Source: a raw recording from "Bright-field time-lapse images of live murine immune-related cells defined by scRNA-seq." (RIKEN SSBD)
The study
The depositors filmed single live mouse cells in bright field, then isolated each with an automated cell picker and profiled it by single-cell RNA sequencing, which gave its type. One set covers three cell lines; the other covers primary peripheral blood mononuclear cells (CD4+ T, CD8+ T and B cells).

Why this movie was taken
It is one recording of many in the primary blood set, collected to pair live images with sequencing-defined types, and was not chosen for any event. It shows one primary CD4+ T cell. Nikon Ti2-E inverted microscope, 20x objective, one focal plane, greyscale transmitted light; brightness is optical contrast and depends on focus, and there is no fluorescent marker. 30 frames, 1 min apart, 0 to 29 min. The field is 32 x 32 µm, enlarged 4x from 100 x 100 pixels (0.08 µm per pixel as shown), so fine detail is limited. Contrast is fixed; no frames were dropped or averaged. The crop appears re-centred on the cell in each frame (inferred), so travel cannot be read. No treatment or control is recorded; medium, temperature and substrate are unknown.

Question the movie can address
What do the cell's outline, size and internal contrast look like over 29 min, and do they change?

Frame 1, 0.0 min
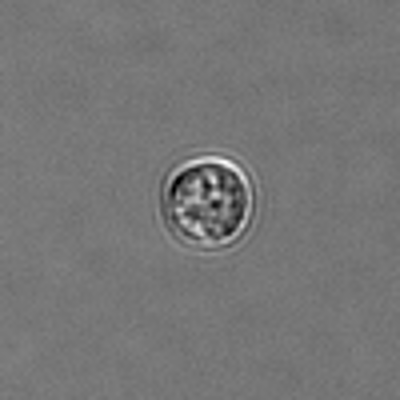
This CD4+ T cell, a helper lymphocyte taken from mouse blood, is round and unpolarised, the form expected of a resting cell that is not crawling. It measures roughly 6.5 to 7 µm across, in the range known for small resting mouse lymphocytes; activated blasts are usually larger. In such cells the nucleus, packed with condensed chromatin, fills most of the volume, leaving a thin shell of cytoplasm with a few mitochondria. Cortical actomyosin under the membrane, together with membrane tension, keeps a suspended lymphocyte spherical. Chemokine or T-cell receptor signals can break that symmetry, producing a leading edge and a rear uropod, or spreading on a surface.

Here the outline is smooth and nearly circular, with no lamellipodium, uropod or bleb, so the cell seems weakly attached or unattached. The intact, refractile edge argues against gross lysis, though it cannot prove viability. The mottled interior probably combines chromatin clumps, nuclear folds and organelles, but without a label no single spot can be assigned, and focus affects its contrast.

With no stimulus recorded, the next 29 min test whether this cell holds its shape, size and internal texture, or polarises, swells or blebs.

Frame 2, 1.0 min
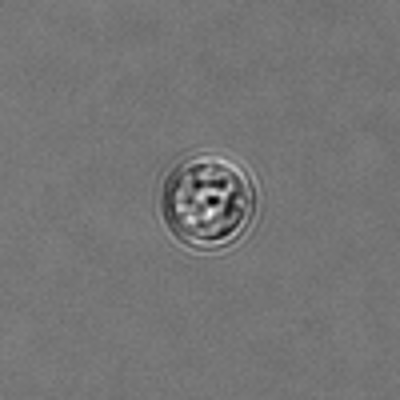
The T cell keeps its round, unpolarised shape and about the same diameter over this minute, so its cortex still balances tension evenly and nothing suggests spreading, swelling or blebbing. Its interior, however, looks largely rearranged: a dark spot near the centre is still present and stronger, while a dark bar and a second elongated dark body now stand out around it where the pattern was more broken up.

Whole-nucleus remodelling within a minute is unlikely in a resting lymphocyte. More probably the loosely held cell rolled or tilted, bringing other nuclear folds, chromatin clumps or organelles into the focal plane. Mitochondria can move on this timescale and may contribute. The rim's bright edge also weakened, so a small focus shift could explain part of the change. One interval cannot separate these causes.

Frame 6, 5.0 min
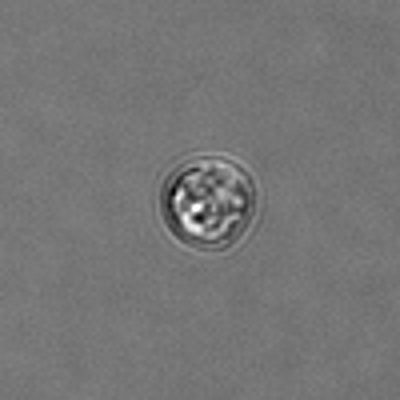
The T cell still holds its round, unpolarised form at about 7 µm, with only a faint flattening on one lower side, too slight to call a protrusion or polarity. Its cortex therefore appears to remain under nearly even tension, while the interior pattern changes at every one-minute step. The central dark spot and dark bar of the last note cannot be followed through, and only a bright patch near one edge seems to carry over from 4 to 5 min, now beside a compact dark spot.

Repeated reshuffling inside a steady outline fits a loosely held cell that keeps turning. A free sphere this size in water would rotate by roughly 40° a minute from thermal motion alone, so no motor activity is needed, though nearby surface contact would slow it. Organelle movement may add to this. Focus drift also remains possible, because the bright rim changes too, so the texture says nothing yet about chromatin remodelling or activation.

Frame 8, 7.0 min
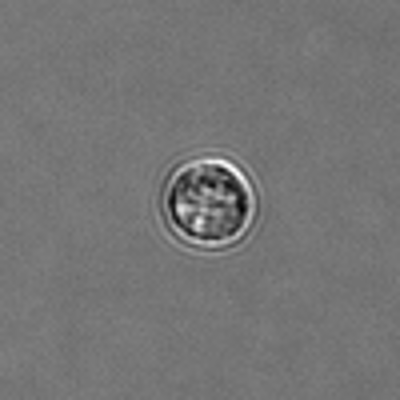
The T cell ends this interval round, smooth and still about 7 µm across, so whatever disturbed its edge did not grow into polarity, spreading or sustained blebbing. At 6 min the rim is interrupted on one side, with dark material reaching the margin beside a bright spot; by 7 min the rim is continuous again and the faint flattening noted earlier is gone. This could be a small membrane fold or short-lived ruffle, which cortical actin can form and retract within a minute, or an organelle turned toward the edge. A single frame cannot decide between them.

The strong bright rim and lower internal contrast at 7 min resemble the starting view, which points to a change in the cell's height relative to focus. That gives focus more weight than my last note did, with rotation probably still contributing. Nothing here requires swelling, lysis or chromatin remodelling.

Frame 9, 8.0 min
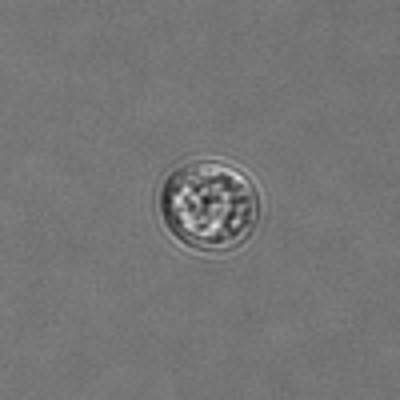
The T cell looks mildly oval at 8 min, about 7.8 by 7 µm where it was nearly circular a minute before, but it has not polarised, and its apparent widening is better explained by a changed height or tilt relative to focus than by swelling. The bright rim of 7 min has given way over much of the edge to a thin dark margin, and the extra width lies along one axis only, while the outermost diffraction ring has barely moved. Real swelling should push the edge out on every side and needs water entry, and no medium change is recorded. A weak, uneven cortical pull could also lengthen one axis.

This plane shows more of the interior: a coarse mosaic of dark and bright patches, probably condensed chromatin and nuclear folds with some organelles, partly bordered by a smoother band. That band may be the thin cytoplasm, wider on one side if the nucleus sits off-centre, but tilt could mimic this. Rotation may contribute, since no patch is clearly traceable from 7 min. No uropod, lamellipodium or bleb has formed.

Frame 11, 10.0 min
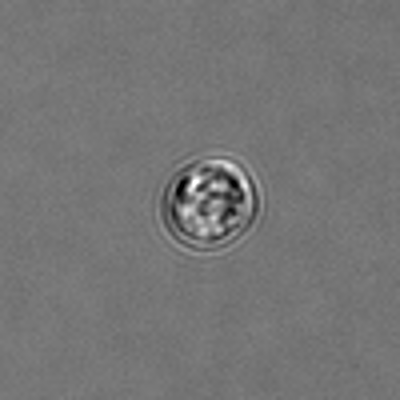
The T cell remains compact and unpolarised, but by 10 min its outline is slightly angular, with two gently straightened flanks and a rounded side between them. Cortical actomyosin may be pulling unevenly or a weak contact may be deforming it. With only one frame, and no lamellipodium or uropod, this is not yet polarisation.

The bright rim returns at 9 min around a boundary again near 7 µm, so the size check set at 8 min gives no support for swelling. Which ring marks the membrane remains uncertain.

A dark patch just inside one margin seems to persist from 8 to 10 min, beneath a bright crescent that broadens. The cell may therefore have turned less here than before. The crescent could be cytoplasm beside an off-centre nucleus, though refraction at a tilted edge could look similar. A second very dark body stands out on the opposite shoulder only at 10 min; an organelle or chromatin fold coming into focus is likelier than new condensation.

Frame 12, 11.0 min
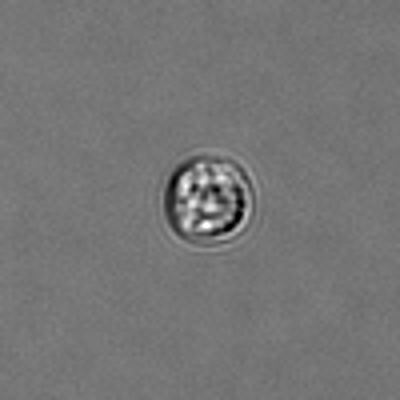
The T cell returns to a nearly circular outline, so the straightened flanks at 10 min were transient and did not lead to polarisation. Cortical tension again looks even. The brief angularity could have been a weak cortical pull or contact, or a tilted view. The boundary stays near 7 µm, with no bleb or lamellipodium.

Inside, the cell now looks lopsided: a broad dark band lies at one margin, while on the opposite side a beaded dark arc is set inward from the edge, beneath a thin bright crescent. This resembles an off-centre nucleus, its peripheral heterochromatin or a row of mitochondria bordering a wider strip of cytoplasm, but uneven refraction could look the same.

The crescent and dark material beneath it have shifted around the periphery since 10 min. Simple in-plane turning does not explain this, because the dark body on the other shoulder has no matching counterpart. Tumbling with a focus change is likelier, so the steadier orientation from 8 to 10 min did not last.

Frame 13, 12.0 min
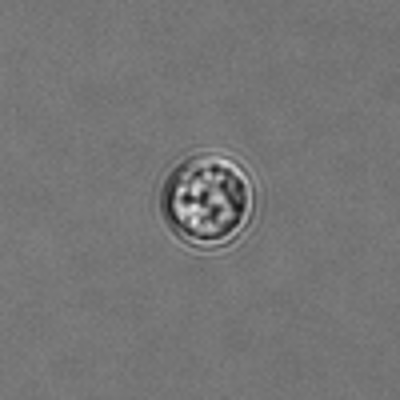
The T cell keeps its round, roughly 7 µm form while its lopsided internal pattern largely disperses, so the strong asymmetry at 11 min depended on view rather than marking a developing front and rear. The heavy beaded arc has thinned into a more even dark border, and the bright rim now follows much of the margin, strongest on one shoulder. Tumbling with a focus change still explains this best. An off-centre nucleus remains possible, but its apparent cytoplasmic strip was not stable.

An oblique dark bar now cuts off a small greyer pocket just inside one margin. In other lymphocytes, the centrosome, Golgi and mitochondria often gather beside a nuclear indentation, so this could be such a pocket seen edge-on; a chromatin fold or overlapping organelles would look similar. Two dark spots near the centre may be the earlier pair shifted by about 1 µm, but the match is uncertain. No protrusion, bleb or swelling accompanies these changes.

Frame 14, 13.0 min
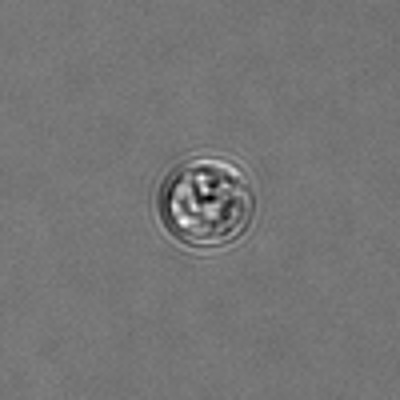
The T cell remains round and about 7 µm across, but its margin is locally disturbed where the small greyer pocket sat at 12 min. The bright rim now stops on that shoulder, and fainter curved bands run below it, outside a dark body, giving that flank a smoother strip up to about 1.5 µm wide. This could be cytoplasm turned into view, or a shallow membrane fold or bulge made by cortical actin. No distinct bleb or lamellipodium stands out, and a tilted, defocused edge could look similar.

The pocket itself cannot be followed, which weakens its reading as a stable nuclear indentation. Inside, a very dark central spot with a short arm replaces the earlier pair, again consistent with tumbling plus a focus change.

The dark margin on the opposite side and the bright upper shoulder stayed put while the interior changed. Part of that asymmetry may therefore be uneven illumination, giving the off-centre nucleus less support than my earlier notes did.

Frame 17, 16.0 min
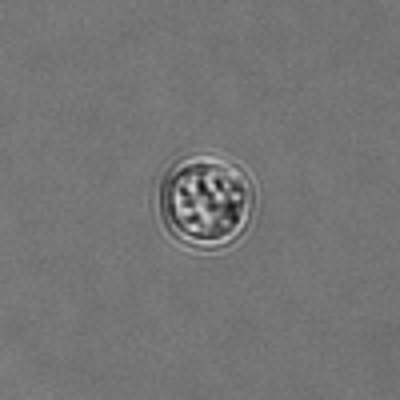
The T cell stays round overall, about 7 µm across, and unpolarised. The disturbed flank seen at 13 min has not grown into a bleb or leading edge. That flank looks straightened at 14 min and slightly uneven at 15 min, and by 16 min a bright rim encloses most of a nearly circular outline, with only a small bright spot and a weaker rim left at the shoulder. A brief, weak cortical pull or a small membrane fold could do this, as could a tilted edge.

Two roughly parallel dark bands, with a paler strip between them, persist from 14 to 15 min, so the cell probably turned little in that minute. They may mark a nuclear fold or cytoplasm beside the nucleus. By 16 min they have given way to scattered dark spots, probably chromatin clumps and organelles in another view, as the returning rim also implies a focus change.

A bright patch on the opposite lower flank remains throughout, so turning may be more limited than my repeated tumbling account suggested, unless uneven illumination produces it.

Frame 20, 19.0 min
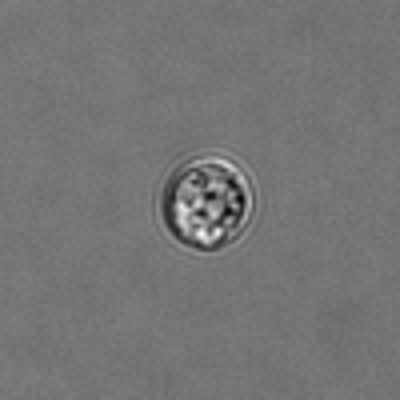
The T cell ends this interval slightly less round. At 19 min its lower end is drawn out into a blunt, dark-edged bulge around two bright spots, with a small notch on the adjoining flank. A weak spot in the cortex, a small ruffle or a weak contact could produce this, as could a tilted edge. One frame does not establish a bleb, uropod or polarity. The body remains about 7 to 7.5 µm across, so swelling is not indicated.

A different flank was disturbed at 18 min, where dark material reached the margin and interrupted the rim; by 19 min that rim is continuous. These brief, shifting irregularities fit minor cortical activity or changing orientation better than a fixed front.

The broad dark margin facing a beaded dark arc beneath a bright rim resembles the pattern at 11 min. Its return suggests that uneven illumination plus focus creates much of the lopsidedness, further weakening the off-centre nucleus reading. Finer spots still reshuffle each minute, probably through turning or organelle motion.

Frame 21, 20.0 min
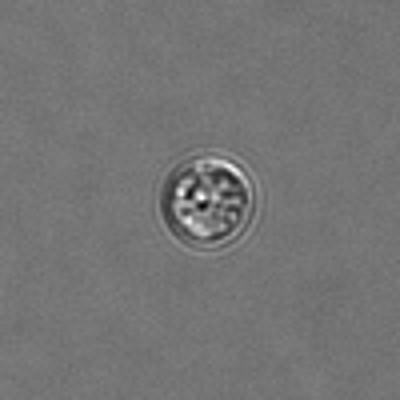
The T cell has lost the blunt lower bulge and notch of 19 min and is again nearly circular, about 7 µm across. The bulge therefore did not become a uropod or a lasting bleb. If it was real, cortical actomyosin could have pulled a small ruffle or bulge back within a minute; turning of a slightly uneven cell could hide it just as well.

A new irregularity sits at the opposite, upper margin, where the bright rim ends abruptly in a small mottled patch. It could be a membrane fold or a peripheral organelle, and one frame cannot decide. Such disturbances keep appearing at different sites, which argues against a stable front and rear.

The beaded arc has broken into short dark bars, and a bright spot paired with a very dark one now lies near the centre, probably a granule, organelle or chromatin fold newly in view. The broad dark margin and the bright shoulder opposite hold their places, so uneven illumination still explains them better than cell polarity.

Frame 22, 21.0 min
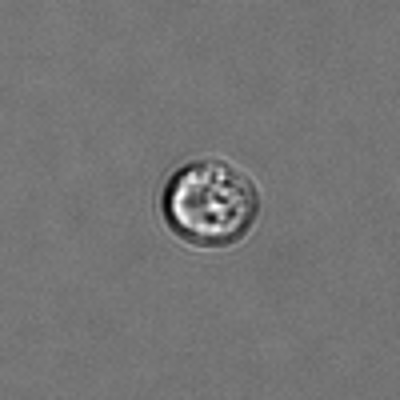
The T cell is now slightly oval, about 7 by 7.6 µm, and a shallow dent flattens one upper shoulder. The outermost diffraction ring dips there too, so the outline itself has probably changed. It still has no leading edge, uropod or distinct bleb. The dent lies close to the mottled patch seen at the upper margin at 20 min, and bright and dark spots remain beneath it. One membrane fold or weak cortical pull may therefore have lasted across this minute, although a tilted, uneven cell could look the same.

The cell's edge also reads differently from any earlier view. The margin opposite the dented shoulder is darker and more continuous than at any time before, the interior is brighter, and the bright shoulder has faded, so a change in the cell's height relative to focus probably accounts for part of the apparent widening. The lopsidedness keeps the direction it has had for most of the recording. Slanted illumination combined with that focus change can explain both the lost bright shoulder and the stronger dark margin without any change in the cell.

Compact dark spots now crowd toward the dented side, facing a smoother grey region. This could be organelles gathered beside an off-centre nucleus, or chromatin clumps seen at another angle. The arrangement needs to persist before it suggests polarity.

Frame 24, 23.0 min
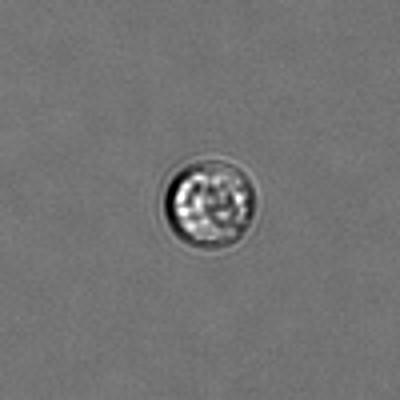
The T cell has rounded up again. The dent and oval form of 21 min are gone by 22 min, and at 23 min the outline is nearly circular, about 7.4 µm across, with no uropod, lamellipodium or bleb. Cortical tension may have smoothed a small fold, or a slightly uneven cell may have turned it out of view.

The dark spots crowded toward the dented side did not stay together, so they fail the persistence test for polarity. At 22 min a paler crescent up to about 2 µm wide, crossed by thin curved bands, flanks a mottled body about 5 µm wide. This resembles cytoplasm beside an off-centre nucleus, or a shallow membrane fold. By 23 min the mottling extends closer to that margin.

The broad dark margin and thin outer ring stay broadly similar throughout, so a large focus change is less likely here than in earlier intervals. Turning, perhaps with organelle movement, therefore better explains this reshuffling. The dark margin opposite the crescent keeps its place, probably an optical asymmetry rather than a cell structure.

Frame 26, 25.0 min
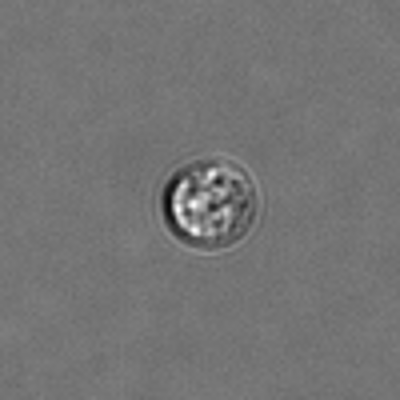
The T cell remains round and unpolarised, with only minor irregularity along one upper shoulder. At 24 min that shoulder is slightly flattened and carries short, curved light and dark bands just inside the margin; at 25 min the flattening has eased, though a pale arc remains nearby. A shallow membrane fold or ruffle, shaped by cortical actin, could look like this and may have lasted across the minute, but a tilted edge would also fit. No bleb, uropod or leading edge develops.

The mottled body again lies off-centre at 25 min, beside a greyer crescent on the same side as at 22 min. If the crescent is cytoplasm next to the nucleus, the cell has not turned freely throughout; if it is optical, it would stay put regardless. The finer spots reshuffle each minute, so organelle motion or partial turning remains likely.

The outline reads about 7.5 µm, but its edge is fainter and interior contrast lower, so slight defocus explains this better than swelling.

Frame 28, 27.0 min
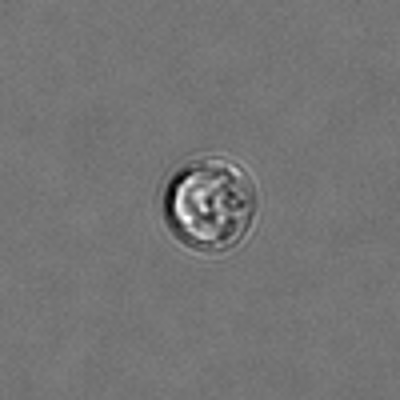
The T cell remains round and unpolarised, about 7.4 µm across, but the layer beneath its upper shoulder changes again without producing a protrusion. At 26 min the outline is smooth, and a dark wedge under a bright streak reaches toward the margin. By 27 min these have gone: two bright segments now lie just inside the upper shoulder above a dark arc, and thin curved bands border a smoother strip along the adjoining flank.

A shallow membrane fold shaped by cortical actin, or cytoplasm beside an off-centre nucleus, could look like this. The dark patches lining the strip may be organelles or chromatin at the nuclear edge.

Irregularities at this shoulder at 20–21, 24 and now 27 min qualify my earlier claim that they keep changing site. A recurrently active patch of cortex is possible, but the opposite dark margin has barely moved, so directional optics could favour this side. The finer interior still reshuffles each minute, consistent with partial turning or organelle motion.

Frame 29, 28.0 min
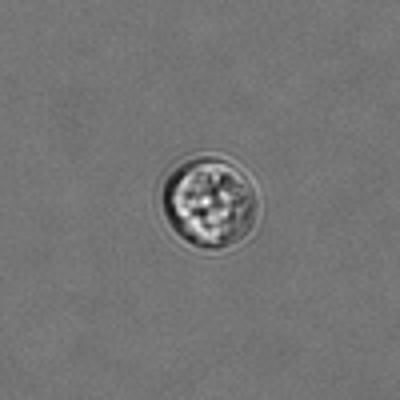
The T cell smooths its upper shoulder again and stays round, about 7.5 µm across, so the disturbance at 27 min also came and went without starting polarity. The two bright segments and the dark arc beneath them are gone, replaced by an even pale band along that margin. If they marked a membrane fold, cortical tension has flattened it within a minute. Partial turning or a small focus change could hide it equally well, since the outer ring now looks more even and the dark line on the adjoining flank has faded.

The interior is now a coarser mosaic of bright and dark patches, probably chromatin clumps and organelles, with no spot securely matched to 27 min. A greyer, lower-contrast zone remains on the flank facing the dark margin, as at 22 and 25 min, but now carries faint streaks instead of curved bands. Cytoplasm beside an off-centre nucleus remains possible, though directional optics would also favour this side. Nothing indicates swelling, blebbing or spreading.

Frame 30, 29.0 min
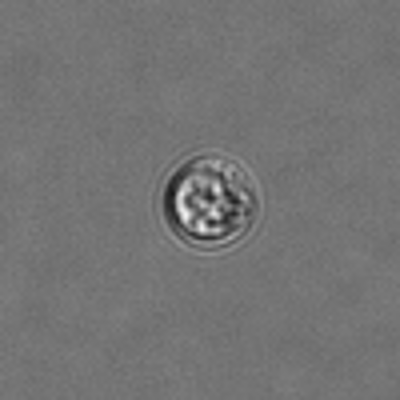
The T cell ends the recording round, unpolarised and roughly 7 to 7.5 µm across, but its contents look strongly off-centre again. A coarsely mottled body about 5 µm wide, possibly the nucleus with its condensed chromatin, now has a dark border facing a paler, grainy crescent up to about 2 µm wide at the upper shoulder. A sphere of that width would hold only about a third of the cell's volume, which is small for a resting lymphocyte, whose large nucleus leaves little cytoplasm (PMC5532204). The visible edge of the body may therefore be partly optical. The crescent could be cytoplasm, with the grains being mitochondria or other organelles; a shallow membrane fold overlying the edge would look similar.

At 28 min this shoulder was an even pale band with mottling close beneath it, so my suggestion that cortical tension had flattened a fold there now looks less likely than a structure turning out of view and back. The dark margin opposite has paled somewhat, and an extra bright band along the lower margin implies some tilt or focus change too.

Over 29 min, no irregularity became a lasting protrusion, and sustained swelling or spreading is not supported. That fits a resting, loosely held lymphocyte, though shape alone cannot establish its activation state or viability.

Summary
A CD4+ T cell circulates as a small sphere: cortical actomyosin and membrane tension hold it round, and a condensed nucleus usually fills most of it until chemokine or antigen signals break the symmetry. No such break occurs here. The cell stays roughly 7 to 7.5 µm across from 0 to 29 min, close to the 6.7 µm sphere implied by the mean volume of mouse blood CD4+ T cells (PMC5532204), without a lasting protrusion, spreading or evident lysis. Its outermost diffraction ring stays near 8.1 to 8.8 µm throughout, with no trend, so the widening along one axis near 8 min does not indicate swelling.

Small departures from roundness came and went within a minute or two: a mild oval at 8 min, straightened flanks at 10 min, a blunt bulge at 19 min, a dent at 21 min. Weak cortical pulls, membrane folds or turning of an uneven cell could explain them. The interior rearranged at nearly every step. The one sustained change begins at 21 min: the dark margin on one side deepens, the bright shoulder opposite fades and the interior brightens, and this lasts to 28 min before partly easing at 29 min. A shift in the cell's height relative to focus is the likeliest cause. At 22, 25 and 29 min a mottled body, possibly the nucleus, sat beside a paler crescent.

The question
The movie answers this partly. The outline is clear: the cell is nearly circular at 0, 7, 16 and 29 min, with brief irregularities at 8, 10, 19 and 21 min. Size shows no sustained trend, but the visible boundary depends on focus (compare the bright rim at 0 and 7 min with the dark margin at 23 and 26 min), so changes of about 0.5 µm cannot be trusted. Internal contrast clearly changes, in fine texture each minute and in the edge and overall brightness from 21 min. Neighbouring frames resemble each other hardly more than frames 12 min apart, even when in-plane turning is allowed for, so turning in the plane alone does not explain the reshuffling. One unlabelled plane cannot separate tumbling, moving contents and focus. Activation state and viability also remain open.

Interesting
1. The lopsidedness points much the same way for most of the 29 min, while the finer spots reshuffle. Other recordings in this set show preferred directions of their own, most steadily in a round B cell, so slanted local illumination is the likelier cause, with moderate confidence. The paler crescent at 22, 25 and 29 min lies on the side this favours, so reading it as cytoplasm beside an off-centre nucleus has low confidence. DNA and membrane dyes with z-stacks would test it.

2. The upper shoulder is repeatedly uneven (13, 20–21, 24, 27 and 29 min). This could be a recurrently active cortical patch, a weak contact or the edge of that crescent. Confidence is low, because the optical asymmetry also favours this side; the dent at 21 min, which bends the outermost ring, is the best case for a real shape change. Imaging an F-actin reporter every few seconds, with and without actin inhibition, would separate active ruffling from passive turning.

3. Internal texture reshuffles within a minute inside a nearly steady outline. The B cell's texture also changes strongly although its edge and focus stay nearly constant, so focus drift need not be the cause; passive tumbling and organelle motion both remain plausible, with moderate confidence that at least one contributes here. Tracking surface-bound beads alongside labelled nuclei and mitochondria would measure each, and comparing fixed cells would show how much persists without active transport.

